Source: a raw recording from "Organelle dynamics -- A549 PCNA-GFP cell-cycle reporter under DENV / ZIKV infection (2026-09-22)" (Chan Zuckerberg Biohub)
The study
Live A549 human lung adenocarcinoma cells, with PCNA endogenously tagged with GFP as a cell-cycle (S-phase replication-focus) reporter, were left uninfected or infected with Dengue or Zika virus at MOI 5 (70,000 cells seeded per well). They were imaged in 3D on the mantis label-free and light-sheet microscope, 28 fields per condition.

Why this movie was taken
It is one field of the uninfected control, well C2, for comparison with the Dengue (C3) and Zika (C4) wells. Left panel: PCNA-GFP fluorescence in white, a projection that may not span the cells' whole depth, reduced in size, gamma 0.55; the brightest parts can saturate. Right panel: label-free phase of the same field, one plane. 0.227 µm per pixel; 91 frames, 30 min apart, from 3 h to 48 h after the other wells were infected. Contrast is fixed, with no correction for bleaching, drift or focus. The machine-predicted nucleus and membrane channels are not shown. Fields of one well can overlap, so they are not independent replicates. The field was not chosen for what it shows and may be uneventful.

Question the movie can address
Without virus, how do the PCNA signal in individual nuclei and the appearance of the cells in phase behave over about 45 h?

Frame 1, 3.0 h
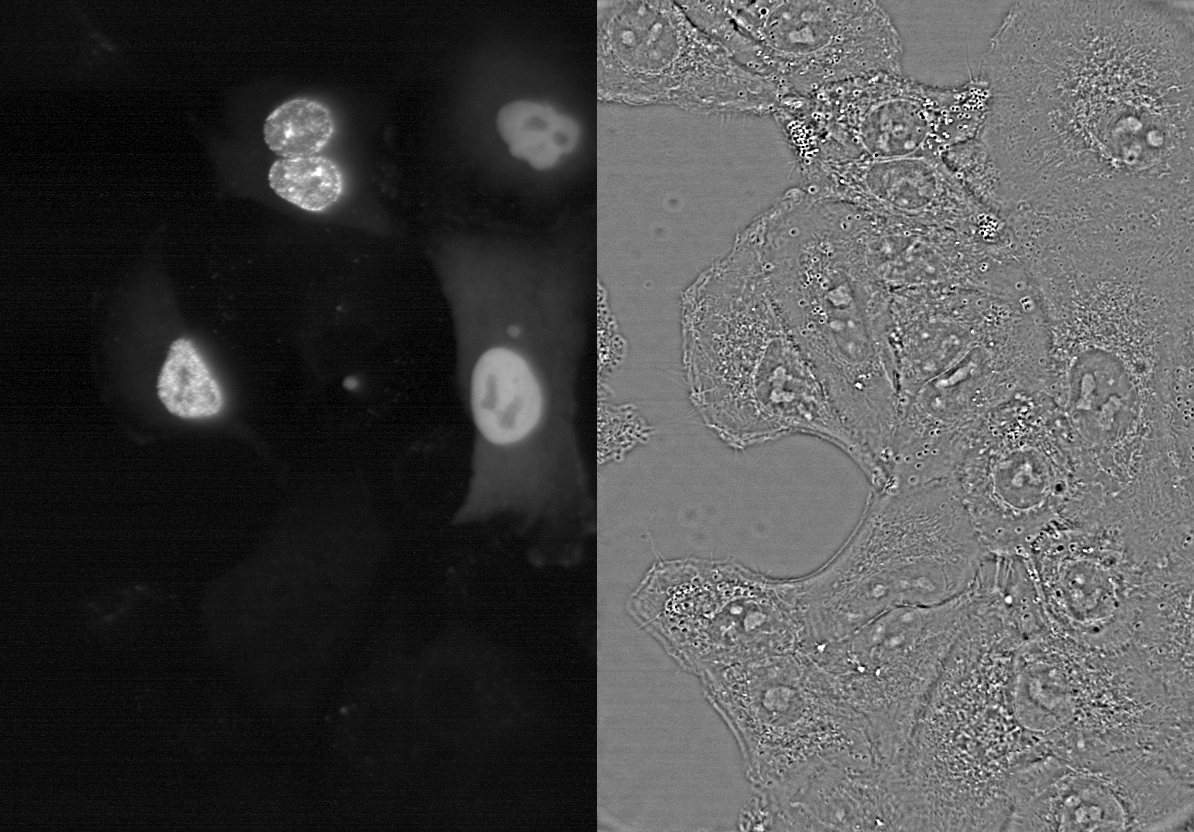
These A549 cells, a lung adenocarcinoma line, form a flat epithelial patch with free edges bordering bare substrate. Phase shows their nuclei, dense nucleoli and granular cytoplasm, with refractile vesicles or droplets packed around some nuclei. PCNA is the sliding clamp that holds DNA polymerases on the template. In G1 and G2 most of it is diffuse in the nucleoplasm; in S phase it loads at replication sites, whose pattern is known to shift from many fine foci in early S to peripheral and perinucleolar foci in mid S, then fewer, larger ones in late S. This uninfected well shows how that cycle and cell appearance run without virus.

Five nuclei carry clear PCNA-GFP, and three are replicating. The touching pair share a pattern of rim and interior foci with a few large clusters, suggesting mid-to-late S; their match suggests sister cells or one binucleate cell. The tapered nucleus near the free edge is filled with fine, dense foci, probably earlier in S. The two smooth nuclei, with dark nucleoli, are outside S, but one frame cannot separate G1 from G2. Most cells seen in phase have little or no signal, probably because they lack or barely express the tagged allele, so their cycle stage is unreadable.

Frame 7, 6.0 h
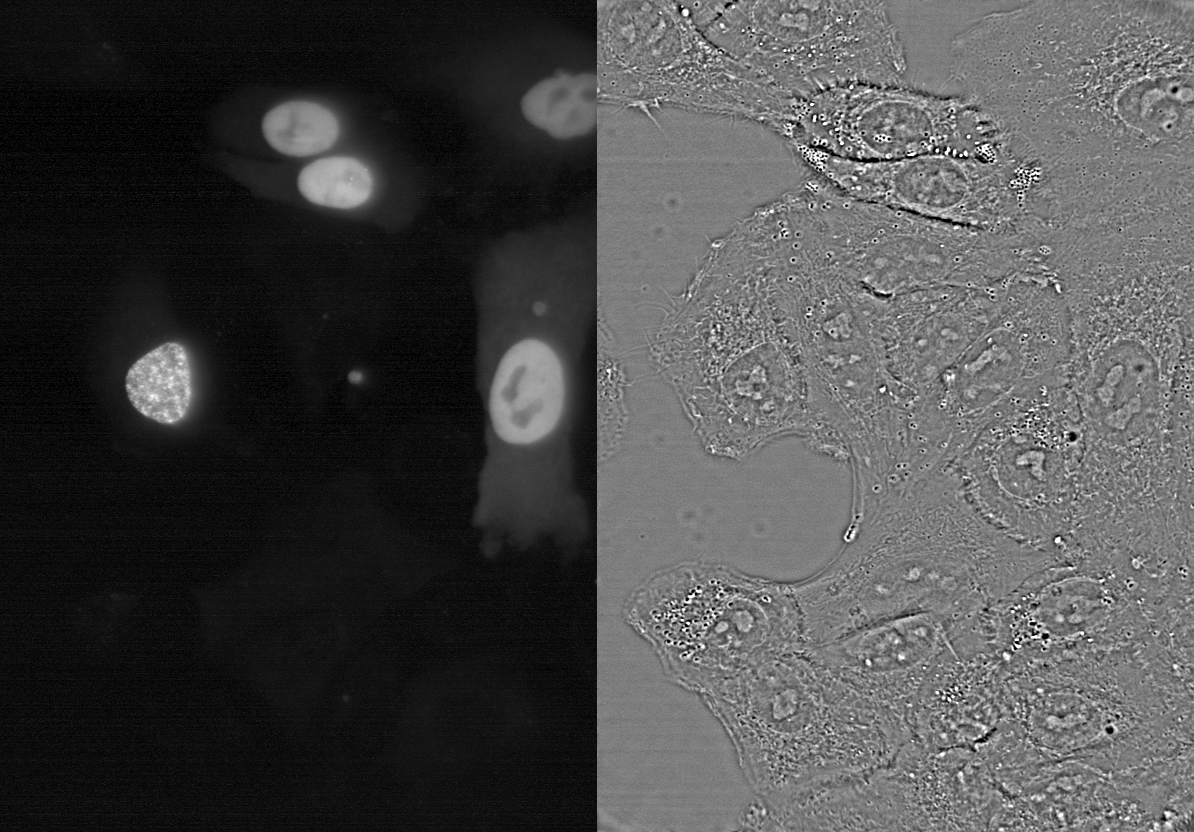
The touching pair finishes DNA replication, confirming the late-S reading: the upper cell is in G2 by 6.0 h and the lower one nearly so. As the last origins finish, PCNA leaves the chromatin: both nuclei resolve into discrete, larger foci by 4.5 to 5.0 h, then the upper becomes almost smooth at 5.5 h while the lower still holds scattered bright foci, of which only one or two small spots remain at 6.0 h. The diffuse nucleoplasmic signal stays strong, so the clamp is mostly released rather than destroyed. A boundary now separates the two cells in phase, and the lower one lags by at least 30 min, favouring sister cells over one binucleate cell.

The tapered nucleus near the free edge keeps replicating, its dense fine pattern opening into more distinct foci as it progresses through S. The two smooth nuclei stay diffuse, so neither entered S; G1 or G2 remains open. Meanwhile edge cells remodel their borders, and one leaves a thin tail beside the gap, consistent with ordinary migration.

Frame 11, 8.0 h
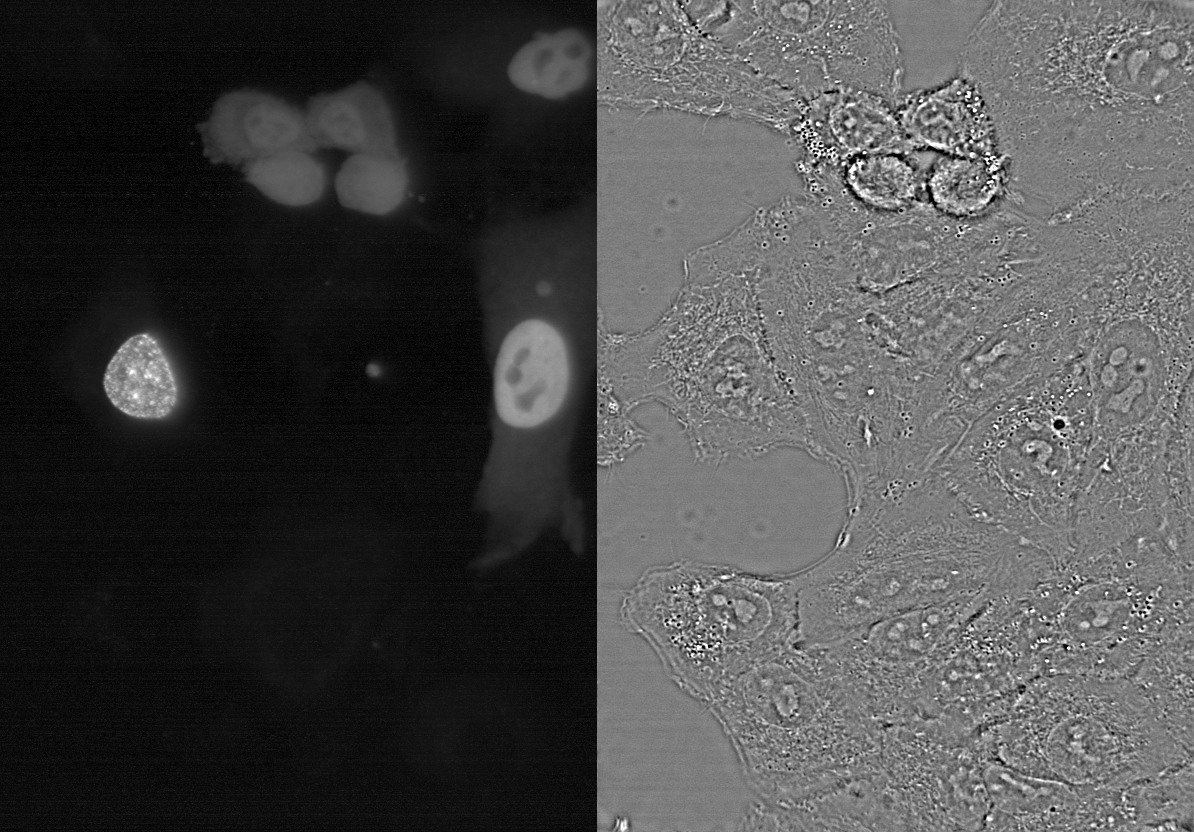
The late-S pair passes through mitosis one after the other, making four daughters. The upper cell has rounded by 6.5 h, and its PCNA floods the whole cell as the nuclear envelope breaks down; it has cleaved by 7.0 h. The lower nucleus loses its last PCNA spots by 6.5 h and stays intact until 7.0 h; its cell rounds by 7.5 h with a faint PCNA-poor band probably marking its chromosome plate, and is two round daughters by 8.0 h. The dimmer PCNA mostly reflects dilution into the cytoplasm, not necessarily destruction. The older daughters are already spreading, their nuclei faintly reappearing from 7.5 h as PCNA begins to be reimported.

The gap from the last foci to envelope breakdown is only about an hour in each cell, a short G2.

The tapered nucleus keeps replicating, now with bright interior clusters among finer foci and little rim enrichment, still compatible with fairly early S. Its cell extends across the gap toward a neighbour. The two smooth nuclei remain outside S.

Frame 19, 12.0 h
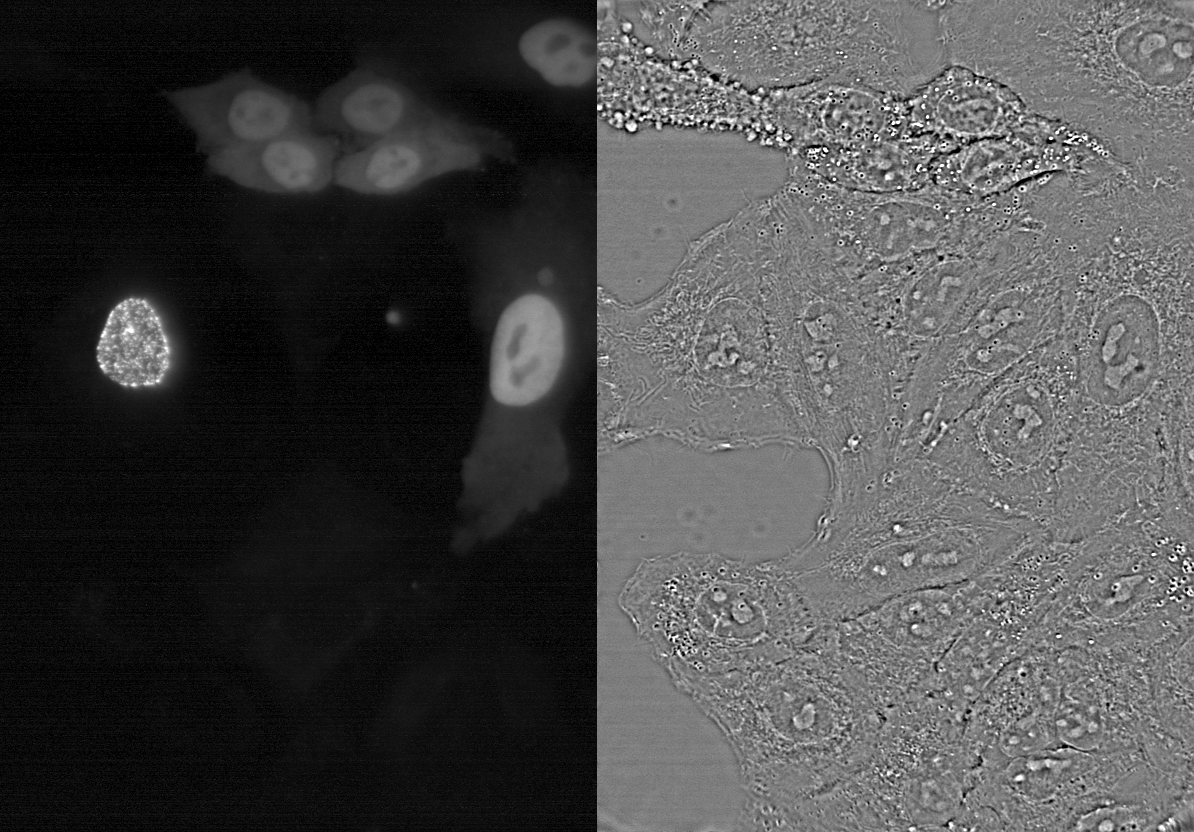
The four daughters rebuild their nuclei and settle into early G1. The younger pair, still without distinct nuclei at 8.0 h, shows them by 8.5 h as PCNA is reimported through the re-formed envelopes. All four then spread and elongate, one with a thin process. Their nuclei stay smooth, so replication has not restarted, and substantial PCNA remains in the cytoplasm.

The tapered nucleus is still in S after at least 9 h. Its interior clusters give way to finer, even foci around 10 h, then rim foci strengthen by 12.0 h, the pattern expected of mid S. The large smooth nucleus has gone 9 h without foci or mitosis, so it is not in a G2 like the pair's one-hour gap. At about 320 to 340 µm² it covers more than twice the area of the new G1 nuclei (110 to 130 µm²); it could be a long G1 or quiescent nucleus, perhaps polyploid, or one arrested in G2.

Cells without readable PCNA are cycling too. One in the lower patch shows two separated chromosome bands at 9.0 h, an anaphase, and then flattens with its daughters. Another beside the daughters rounds at 10.5 h, is blebbing heavily at 11.0 h with a second blebbing body beside it, and is spreading by 12.0 h, probably after mitosis rather than dying.

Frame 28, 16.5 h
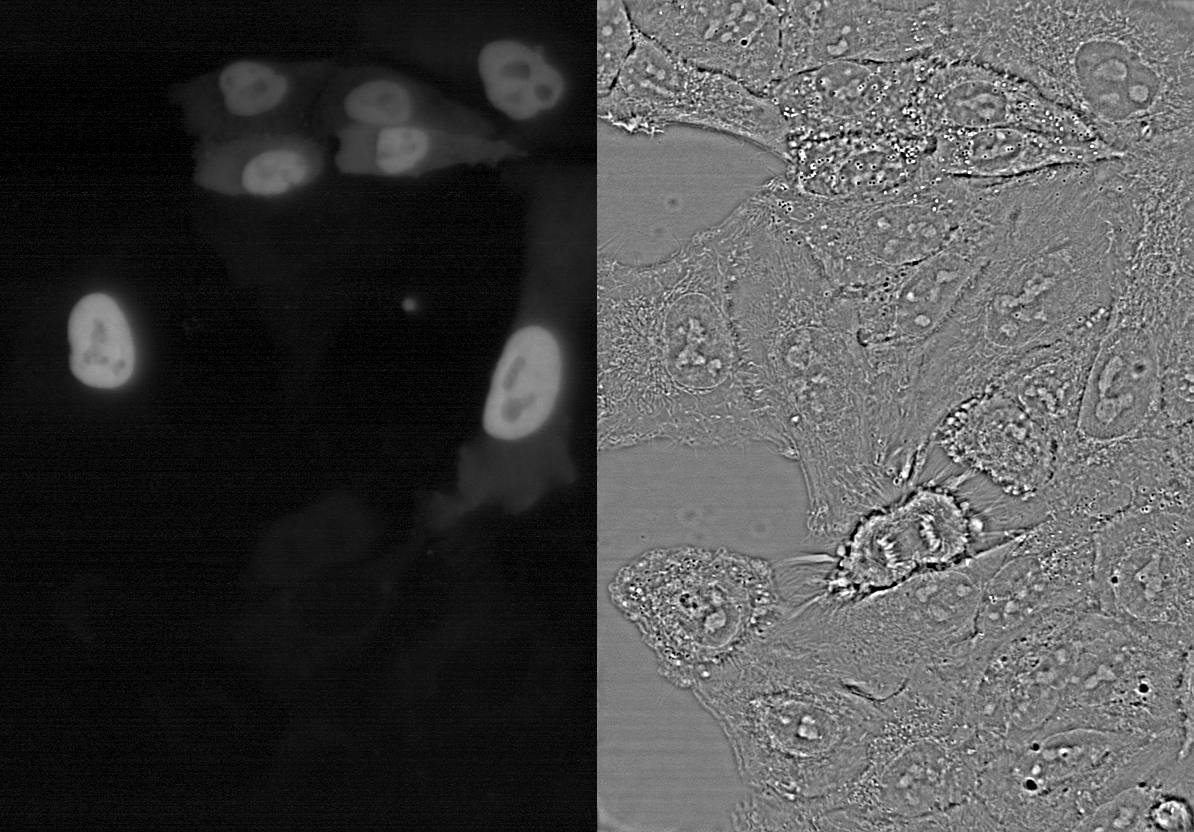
The long-replicating tapered nucleus finishes S phase and enters G2. Its foci coarsen and thin out by 14.0 h, a late-S pattern; at 15.0 h only faint spots remain, and by 16.0 h PCNA is smoothly nucleoplasmic and excluded from nucleoli, as expected once clamps are unloaded. This cell replicated for at least 11 h and has not yet rounded for mitosis.

Two neighbours with little or no PCNA signal show the cycle continuing in phase. The first has rounded by 15.0 h, is two separate daughters at 15.5 h and then flattens. The second retracts around 16.0 h and at 16.5 h holds two parallel chromosome-like bands, probably anaphase, with retraction fibres still anchoring it.

The four daughters remain in G1 about 9 h after division, and the large smooth nucleus still shows no foci. The cell that blebbed beside the daughters has lost its blebs and lies flat, so it survived.

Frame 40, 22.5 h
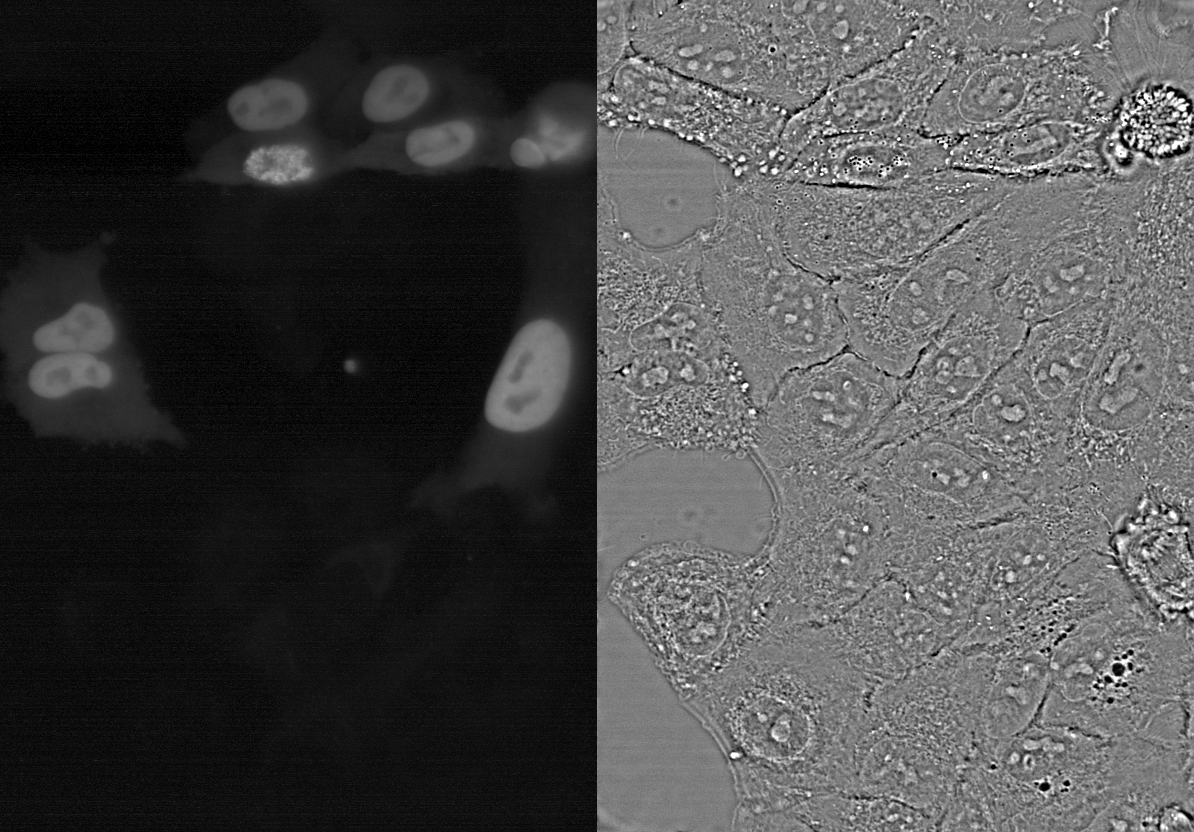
The cell that replicated for at least 11 h divides, while one of the earlier daughters starts a new S phase. The long-replicating nucleus is still intact but indented at 17.5 h; at 18.0 h its cell is a sphere held by retraction fibres, with PCNA throughout and a dark band where the chromosome plate probably lies; by 18.5 h two spreading daughters have faint, rounded nuclei. Its G2 lasted about 1.5 to 2.5 h, longer than the pair's. Reimport then brightens both daughter nuclei, which stay smooth, as expected in G1, but lengthen and become lobed by about 20 h.

Among the four older daughters, one nucleus is smooth until 20.0 h, gains foci at 20.5 h and is densely filled by 22.5 h as clamps load at replication sites. Its G1 lasted about 12 to 13 h; the other three remain smooth, so G1 length varies even among these closely related cells.

The smaller smooth nucleus, without foci for over 18 h, collapses at 22.0 h: within 30 min its cell rounds into a heavily blebbed ball and the nucleus shrinks and wrinkles while keeping concentrated PCNA. By 22.5 h a compact PCNA-bright body bulges out. Elsewhere in this field mitosis spreads PCNA evenly through the cell, so death is more likely than division. The large smooth nucleus is unchanged. Unlabelled cells reflatten after dividing, filling the patch.

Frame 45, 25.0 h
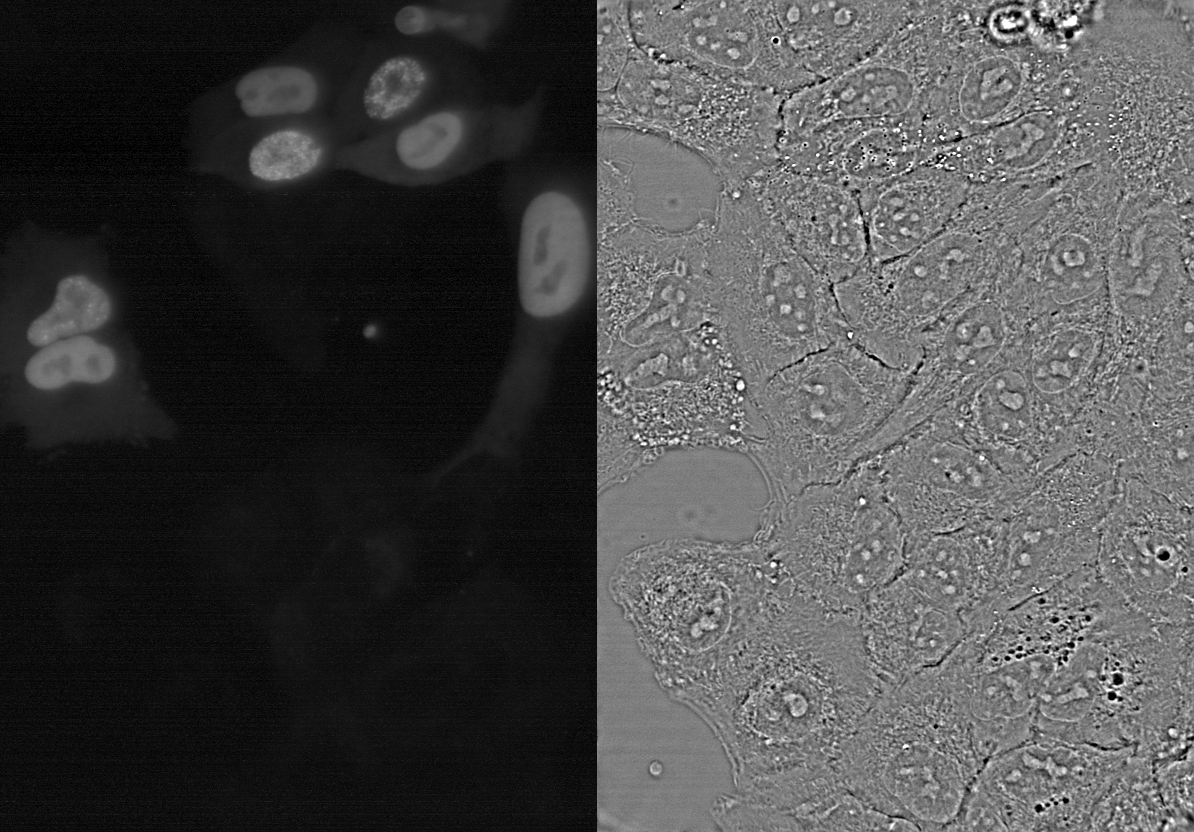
Two more cells start replicating, while the cell that rounded abruptly is probably dying. Among the four older daughters, a second nucleus is smooth until 23.5 h and gains clear PCNA foci at 24.0 h, after about 17 h in G1; the first keeps replicating with a dense pattern and the other two stay smooth. One daughter of the long-replicating cell shows small foci by 25.0 h, probably early S, only about 6.5 h after division, while its sister remains smooth. G1 length thus varies widely here.

The rounded cell never cleaves into two daughters: it stays blebbed, shrinks around compact PCNA-bright bodies and moves over its neighbours, favouring death and detachment over mitosis.

Just below the older daughters, a cell with barely detectable PCNA rounds on retraction fibres at 23.0 h, has divided by 23.5 h and flattens. The large smooth nucleus, still without foci after 22 h, moves forward as its cell draws out a long tail: non-replicating but motile.

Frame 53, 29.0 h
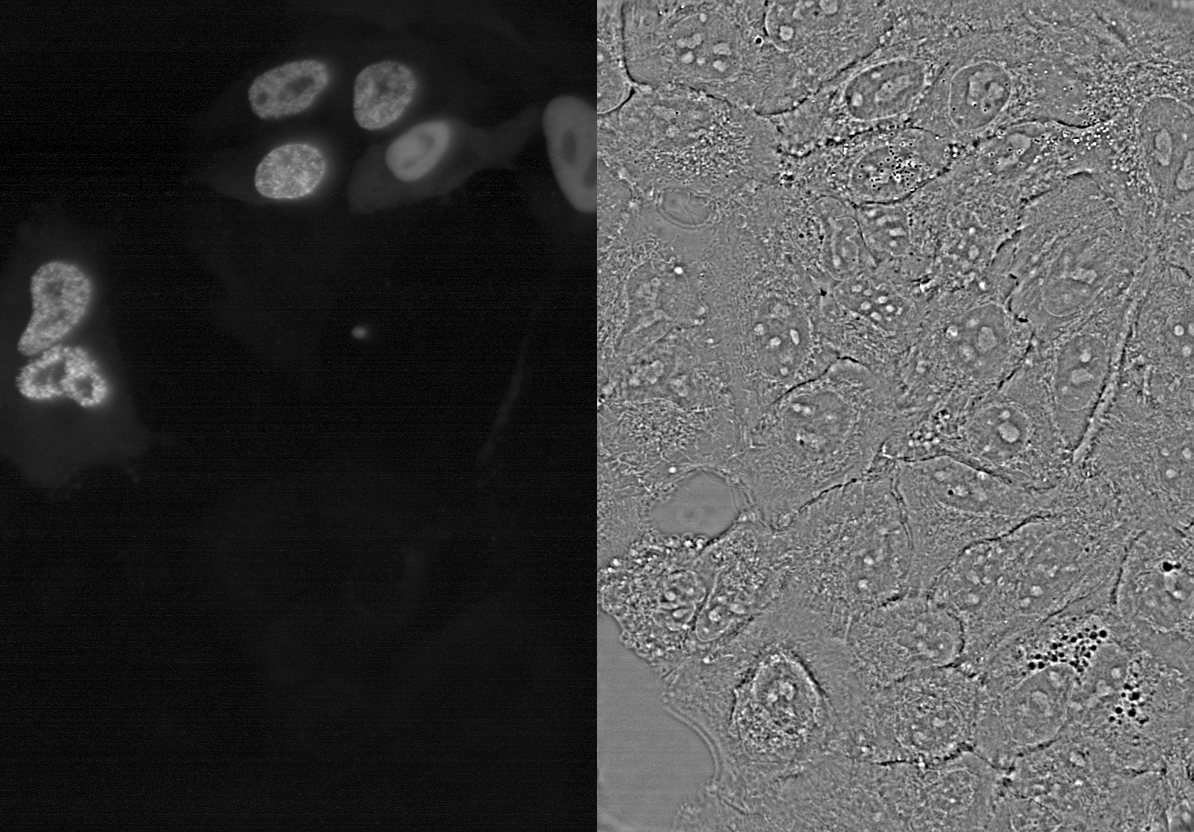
Most of the labelled cells are now replicating, as two more smooth nuclei enter S phase. A third of the four older daughters shows its first small PCNA spots at 26.0 h and clear foci by 26.5 h, after about 19 h in G1, while the fourth stays smooth. In the younger pair, the lower sister is smooth at 27.0 h, gains small foci at 27.5 h and strong patches around its nucleoli by 28.5 h, giving a G1 of about 9 h and a start about 2.5 h behind its sister. Her sister's first coarse clusters become finer and more even by 29.0 h, so coarse foci alone do not prove late S in these cells.

An unlabelled edge cell rounds on retraction fibres at 27.5 h and is already two cells at 28.0 h, as another cell farther into the patch rounds; by 29.0 h the edge pair has flattened with a boundary between its nuclei. Spreading neighbours narrow both substrate gaps. The large smooth nucleus, still without foci, migrates toward the field edge as its tail thins. The refractile dying cell leaves view, consistent with detachment.

